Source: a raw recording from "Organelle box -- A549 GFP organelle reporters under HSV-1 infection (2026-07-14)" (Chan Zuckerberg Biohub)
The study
Live A549 human lung adenocarcinoma cells, each well carrying one GFP-tagged organelle marker, are left uninfected or given mCherry-tagged herpes simplex virus 1 (HSV-1) at MOI 3, and filmed on a spinning-disk confocal.

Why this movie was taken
It is one of 32 infected fields with this marker (wells C3, D3); 18 uninfected fields (A3, B3) are the controls. The collection records organelles, cell shape, virus signal and nuclei together; this field was not chosen for what it shows. Four panels: top left, GFP labelled ATG101 (autophagosome formation sites), maximum projection that may miss part of the cells' depth; top right, label-free phase; bottom left, viral mCherry, which fills infected cells; bottom right, Hoechst (DNA); the last three are one plane each. The marker name is doubtful: the pattern matches EDC4 (P-bodies) on other plates, so lines may have been swapped. Six frames, at 0, 3, 6, 9, 12 and 15 h after virus addition; 0.351 µm per pixel. Fluorescence uses gamma 0.7 and fixed contrast; bright parts can saturate. Bleaching, drift and focus are uncorrected, and cells can move, divide or detach unseen between frames.

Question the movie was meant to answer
Do the GFP pattern, cell shape, mCherry signal and nuclei change over 15 h after virus addition, and if so when and in which cells?

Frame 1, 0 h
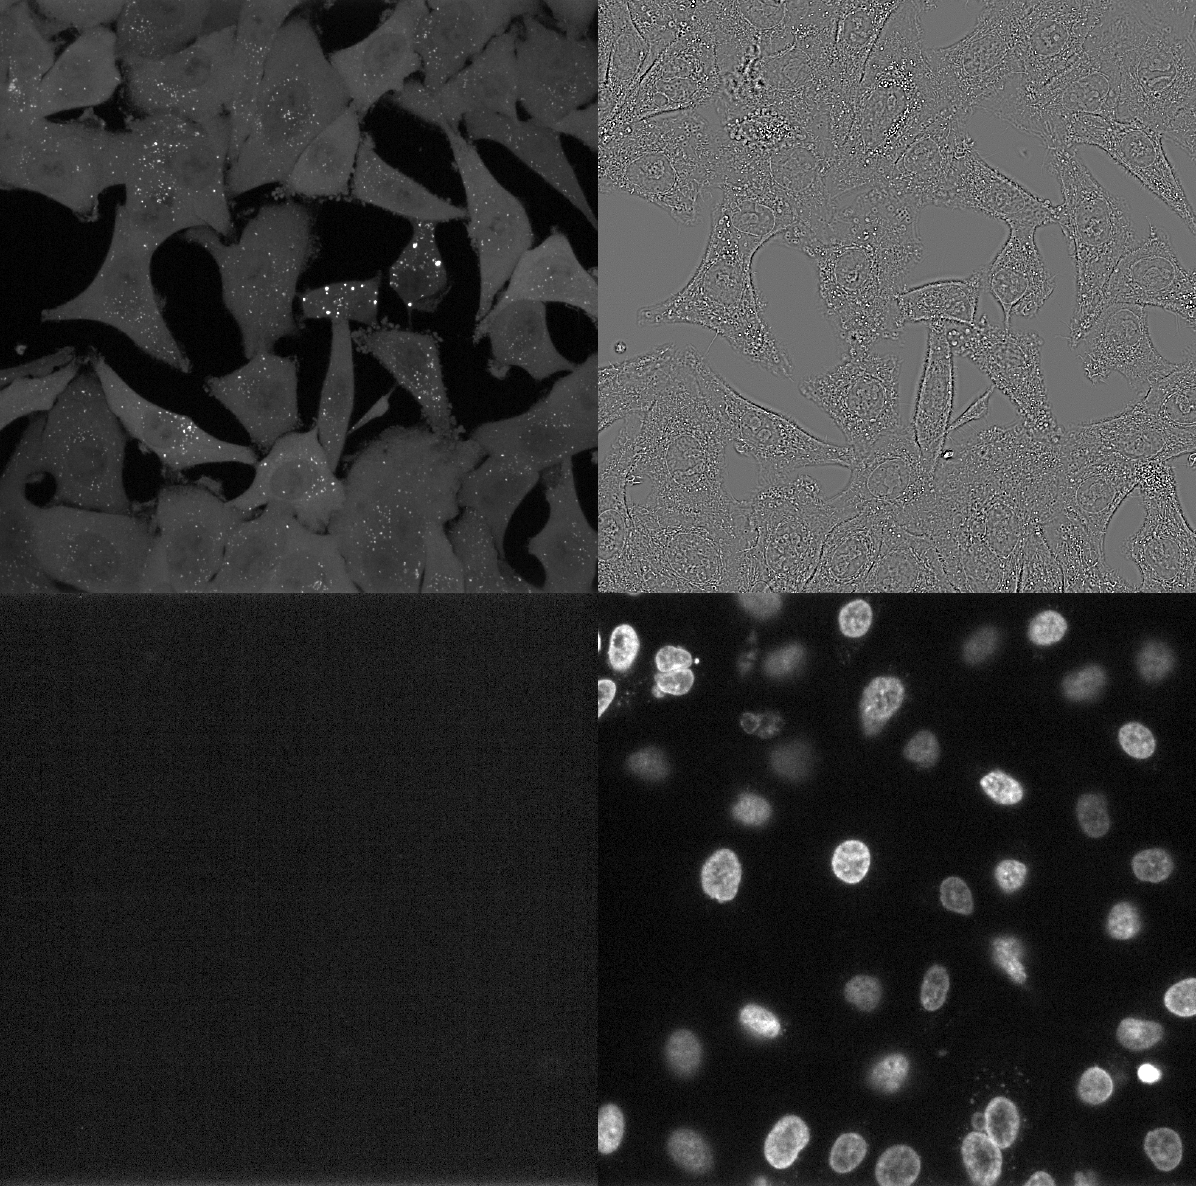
These A549 cells, flattened lung-derived epithelial cells, are at the start of their encounter with HSV-1 and still look like a largely healthy monolayer. They are spread, touch many neighbours and leave bare gaps, and most nuclei are smooth ovals with textured chromatin. One spread cell near the lower edge is already binucleate, its two touching nuclei accompanied by a micronucleus; its chromatin is naturally denser at the rims. The viral mCherry panel is empty, as expected before the virus has delivered its genome to the nucleus and had the reporter made there.

The GFP-tagged protein is mostly dissolved in the cytoplasm, slightly weaker over nuclei, with a fraction gathered into many small puncta. If it is ATG101, part of the ULK1 complex, these could be sites where autophagosomes begin. If it is EDC4, they are P-bodies, condensates of mRNA-decapping factors and repressed mRNA. So many discrete dots without obvious starvation perhaps fit P-bodies better, but the image cannot settle this.

In other work, HSV-1 degrades mRNA through its vhs protein, restrains autophagy through ICP34.5 and remodels the nucleus for DNA replication, so either identity could respond.

The cells already differ: two central neighbours hold fewer, much larger puncta in a dim cytoplasm. Similar coarse-punctate cells occur in uninfected wells, so this is probably a variant within the cell line rather than a response to virus. One compact, very bright nucleus and some fragmented DNA beside granular cells suggest a little background death, which should not be credited to the virus.

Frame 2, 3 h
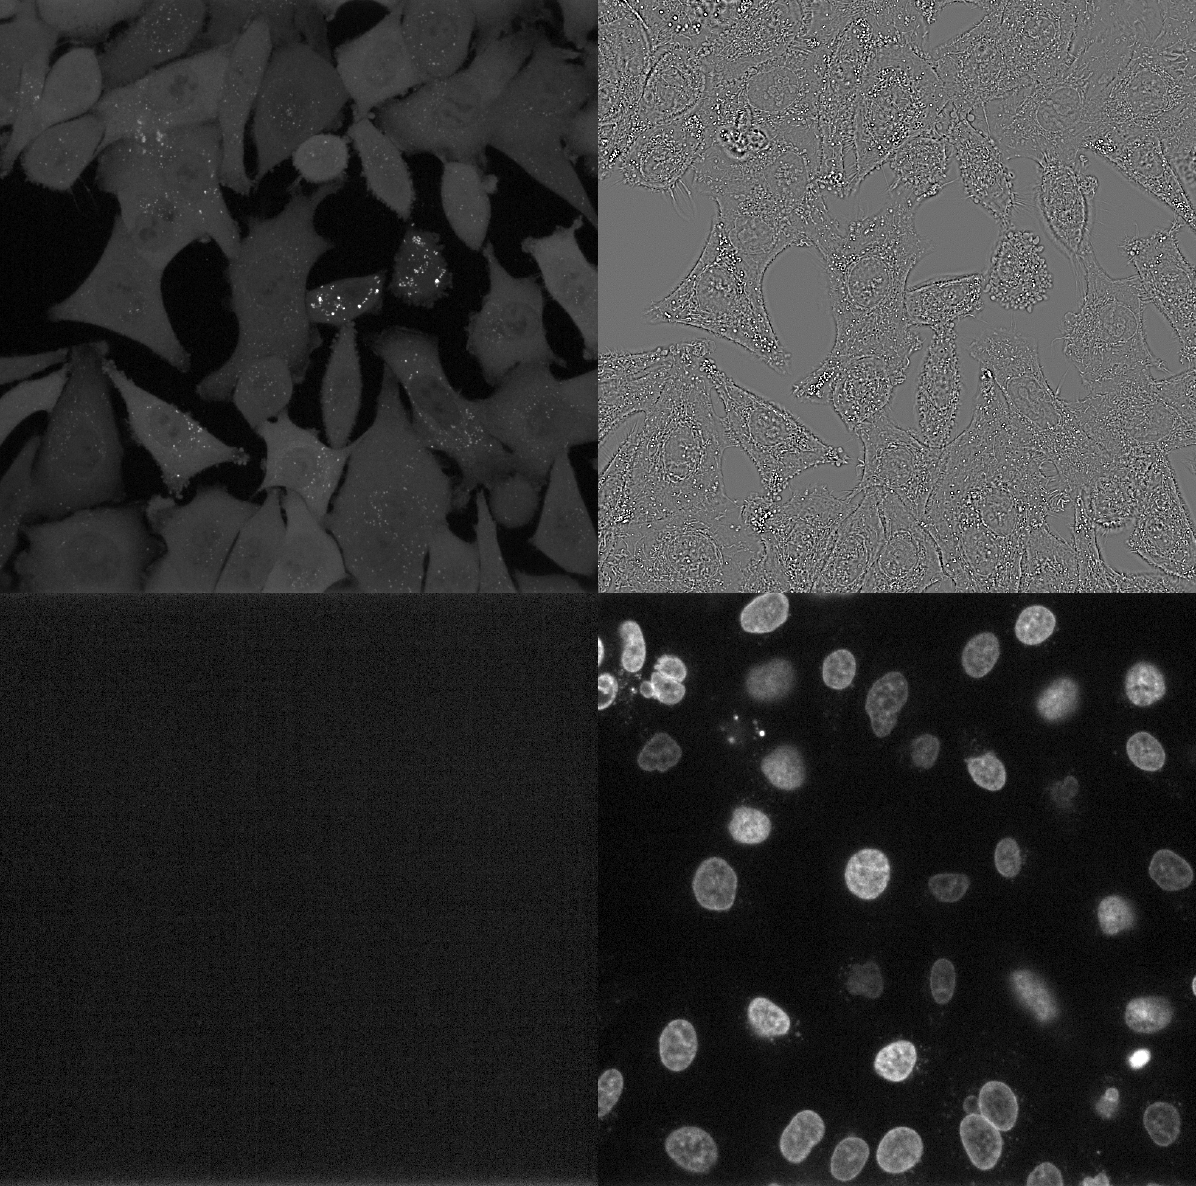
Many cells have lost most of their GFP puncta while keeping diffuse cytoplasmic GFP: distinct puncta fall by more than half, and the diffuse signal dips by about a fifth. Assemblies have therefore disappeared faster than the dissolved protein, although nothing shows that their contents moved into it. Uninfected fields lose about 40 to 50% of their puncta over the same three hours, so most of this fall is probably a shared response to handling, medium or imaging. In other work, tegument vhs cuts mRNA before new viral proteins accumulate (PMC7925104) and could add to the loss if these are P-bodies, but it is not needed to explain it.

The loss is uneven: the two central cells still hold bright puncta, now more numerous and irregular than their earlier large dots, and a few spread cells keep small ones.

Several cells have narrowed or partly rounded, some trailing fine retraction fibres, which suggests weakened adhesion alongside ordinary motility. Here the infected well does diverge: uninfected cells spread into their gaps over this interval, whereas these do not. Viral mCherry remains undetectable, so infection could be acting below detection.

Most nuclei keep ordinary chromatin texture, and their sharper outlines may reflect focus. The fragmented DNA beside the granular cell has become a few bright specks, continuing the death already present at 0 h.

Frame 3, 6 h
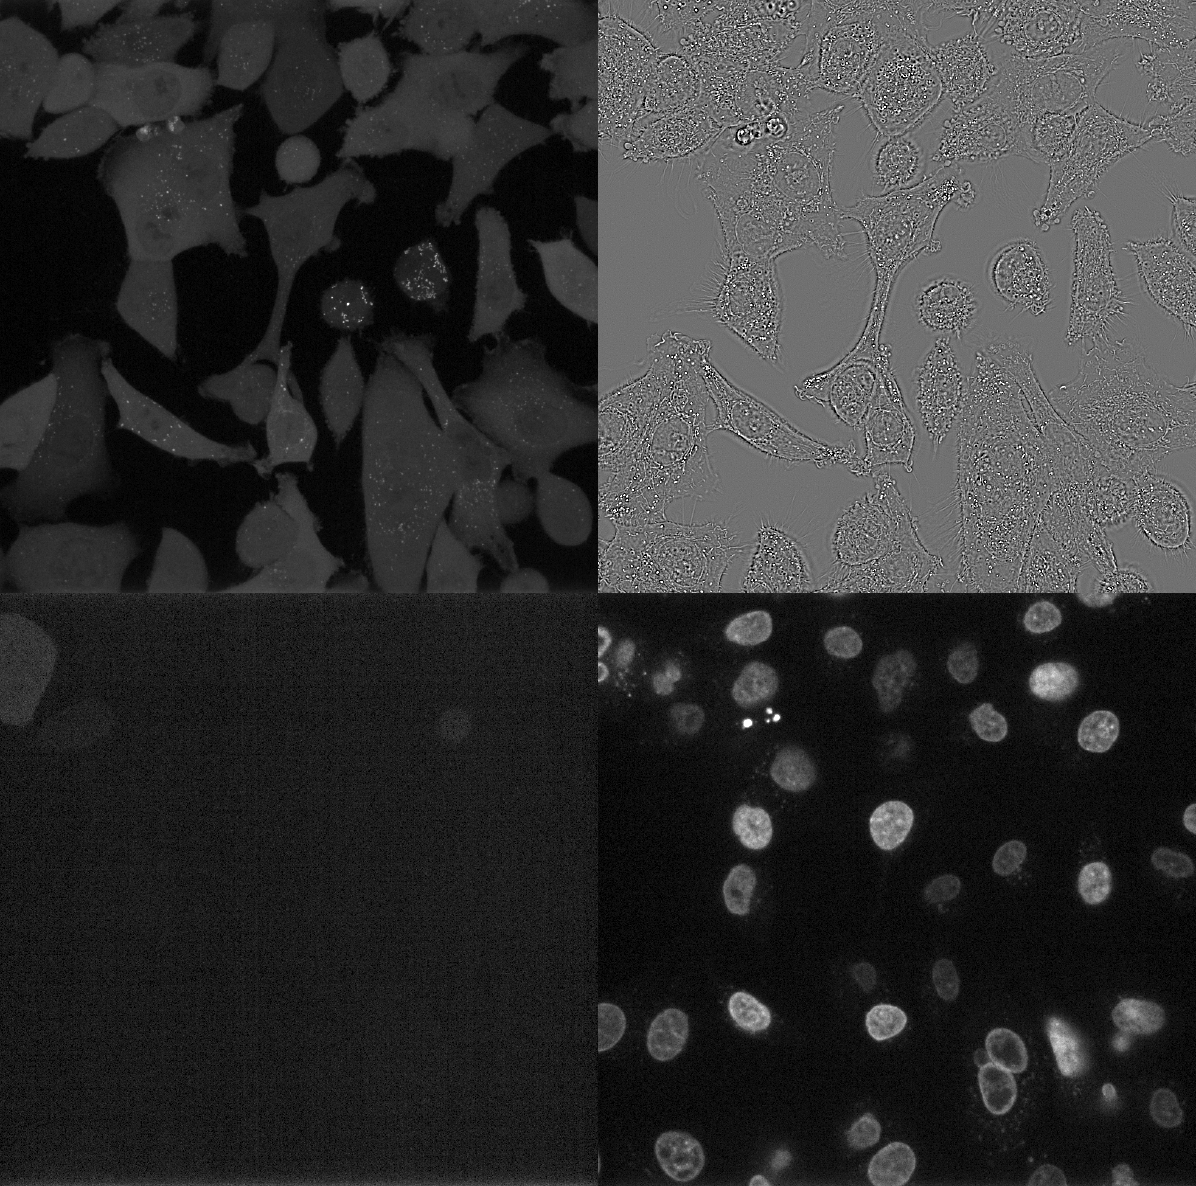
HSV-1 gene expression has now become detectable: faint mCherry fills a large cell and its neighbour at the upper-left edge, plus one small rounded cell at upper right. The reporter therefore came on between 3 and 6 h, unevenly; the dark cells may be uninfected or simply slower.

The two nearby mCherry-positive cells have mostly diffuse GFP and few puncta, but so do many dark cells, so punctum loss does not track the reporter. Some spread dark cells retain or show fine puncta, and the two central cells keep theirs despite rounding up, so rounding alone does not dissolve them.

Contraction has become the clearest change. Cells now cover about 58% of the field, down from 74% at 3 h, while uninfected fields keep filling in, and one central cell is drawn out along a thin tether. Exposure to virus is therefore the likely cause, even though most contracting cells are still mCherry-negative. In infected fibroblasts, vhs lowers expression of integrin-adhesion and matrix genes before 8 h (PMC7925104), which could loosen cells this early; adhesion was not measured here.

Most nuclei remain textured. The binucleate cell's paired nuclei have bright rims, but they had them from the start and the contrast has not increased. A better hint of early remodelling is a spread, still-dark cell at lower left, whose chromatin has drawn into strands around several clear patches; uneven normal texture remains possible.

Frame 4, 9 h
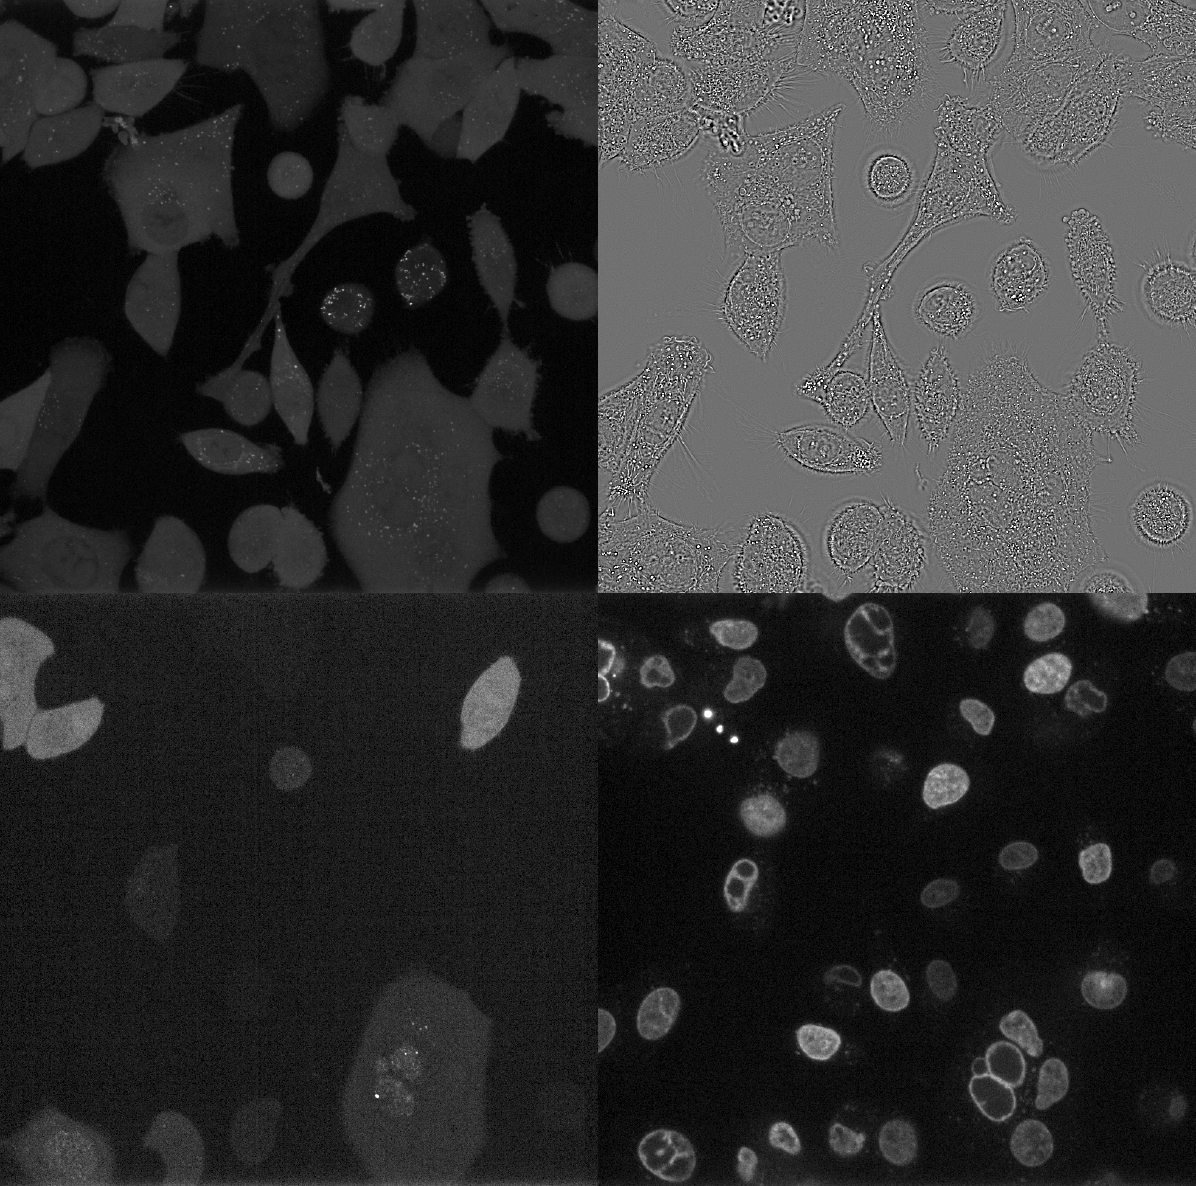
HSV-1 has now visibly remodelled several nuclei, probably as viral DNA replication compartments expand and push host chromatin to the rim. The binucleate cell's paired nuclei have become hollow rings, with rim-to-centre contrast about 4 where it had been 2 to 3; their previously dark cell is mCherry-positive, and mCherry is concentrated in specks over them. Other mCherry-positive cells show chromatin-poor compartments, while a large upper cell has them with mCherry only just above background, so reporter brightness is not a strict clock of nuclear progress.

The reporter has brightened strongly in the upper-left pair and appeared in more cells, now filling about a quarter of the cell-covered area. The hollow nuclei share one broad mCherry-filled outline with three textured nuclei. Since only two nuclei and a micronucleus belonged to the original cell, neighbouring cells may have fused with it, though overlap is possible.

That cell still has many fine GFP puncta, whereas the brightest mCherry cells have few. The rounded central pair stays dark, with intact nuclei and bright puncta, so neither rounding nor punctum loss alone identifies infection.

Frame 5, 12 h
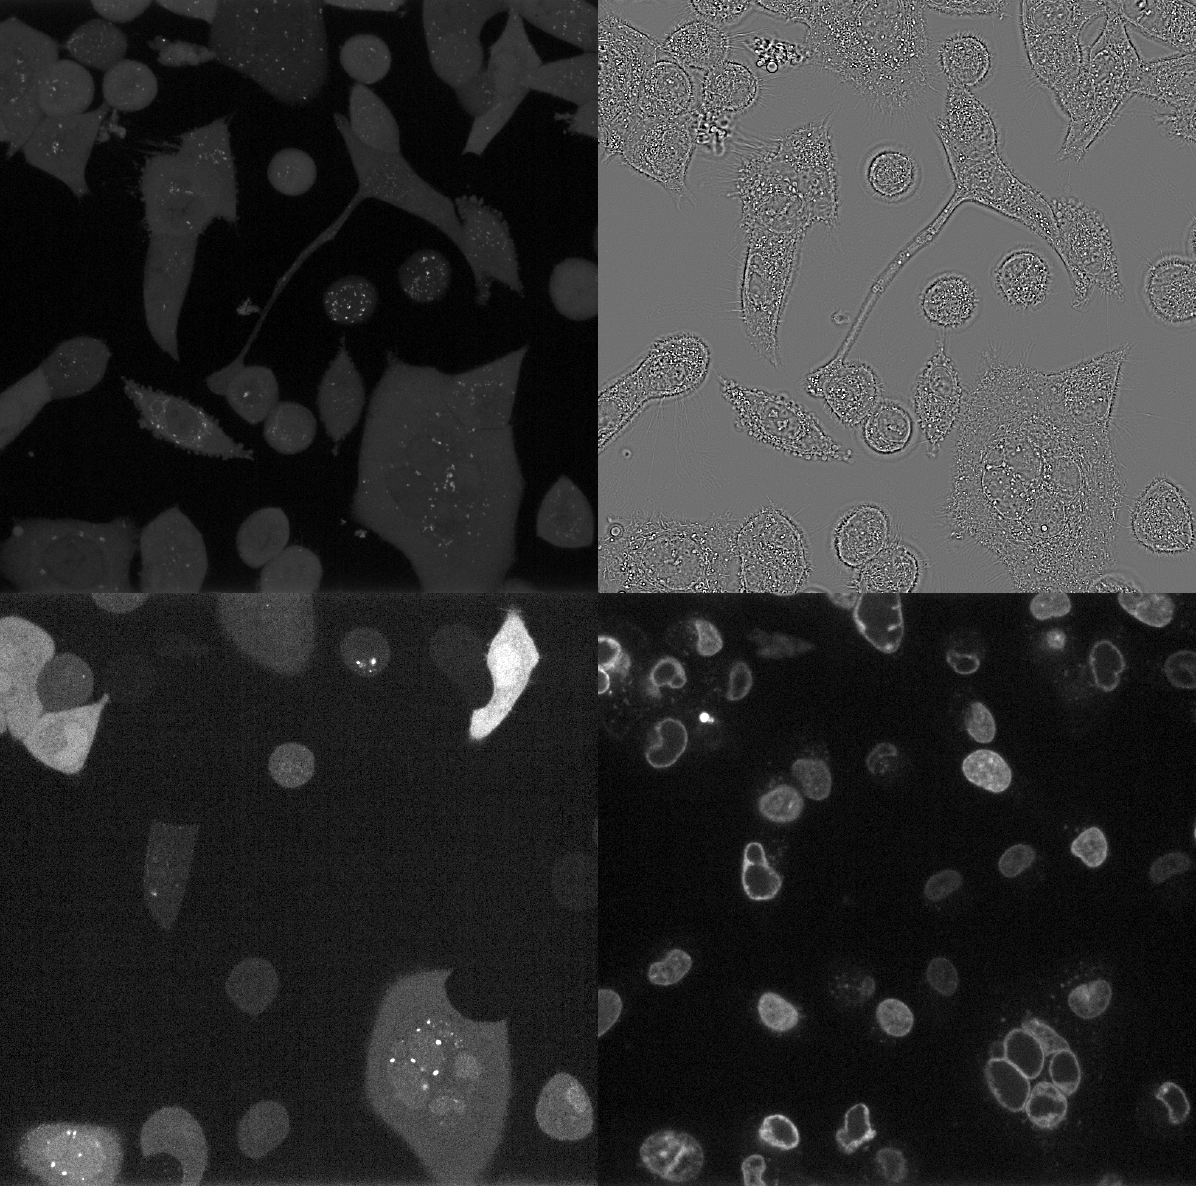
HSV-1 has now extended nuclear takeover within the multinucleated cell. Of the three textured nuclei that shared its mCherry-filled outline at 9 h, one is hollow, one has a cleared centre, and the third remains textured and flattened against the group. All have drawn together around the original pair. This gathering, with one even cytoplasmic fill, makes fusion the better reading than overlap. A neighbour pressed into its edge stays sharply mCherry-dark with a largely textured nucleus, so contact alone has not mixed their contents.

Elsewhere, the large upper cell has turned clearly mCherry-positive after its nucleus remodelled, and the compartments in that nucleus have merged into one large hollow, probably as viral replication compartments grow and coalesce. Several other cells have switched on the reporter, which now fills nearly half the cell-covered area, and mCherry is enriched over some remodelled nuclei. Its bright specks could be viral assemblies or aggregates.

GFP puncta in the fused cell now gather among the nuclei, perhaps because its cytoplasm has reorganised, so late infection need not dissolve them. An mCherry-dark spindle cell with an intact nucleus now shows a conspicuous thread-like GFP network around that nucleus; it may be at an early stage of infection or simply stressed. The rounded central pair still keeps puncta, intact nuclei and no clear mCherry.

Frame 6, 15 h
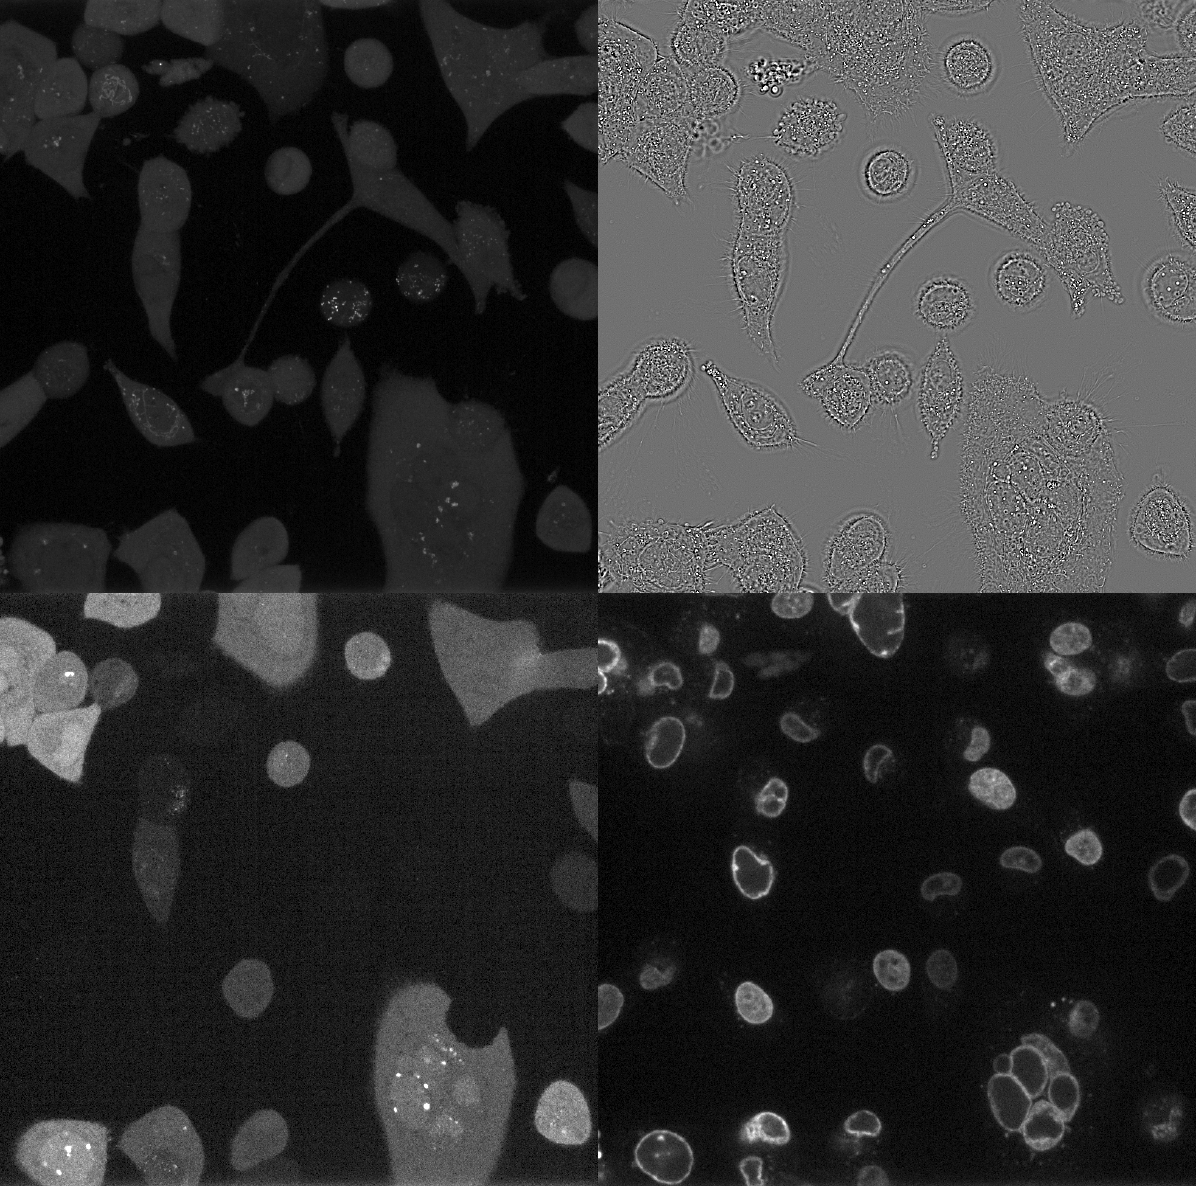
HSV-1 may have fused a second group of cells, but the evidence is weaker than for the first. The intensely mCherry-filled narrow cell at upper right is gone as a separate shape, and a wide, evenly and more moderately filled cell now occupies its place and that of its dimmer left neighbour. Mixing into a larger cytoplasm would explain the dilution and the neighbour's sudden brightening. However, the bright cell's hollow nucleus is not clearly found among the textured nuclei there, so detachment or displacement remains possible. The arm reaching in from the other side keeps its own edge, and mCherry roughly adds where they meet, so it overlaps the wide cell rather than clearly joining it. The first syncytium still excludes its mCherry-dark neighbour, now rounded against its edge, so contact alone is still not enough.

Nuclear takeover has advanced: the patchy nucleus at lower left and the two-lobed nucleus at centre left are each now largely one hollow, probably as replication compartments merged. The cell just above the latter has newly remodelled chromatin and mCherry specks despite faint diffuse signal.

GFP puncta have become fewer and coarser in the syncytium, perhaps by coalescence. The mCherry-dark spindle cell keeps its perinuclear threads, and a rounded mCherry-positive cell at upper left now has a coarse GFP network too. Another infected field shows such networks late and none stood out in three uninfected fields, so they are probably linked to virus exposure though not to reporter level. The dark central pair keeps clumps; its nuclei have become indented but not hollow.

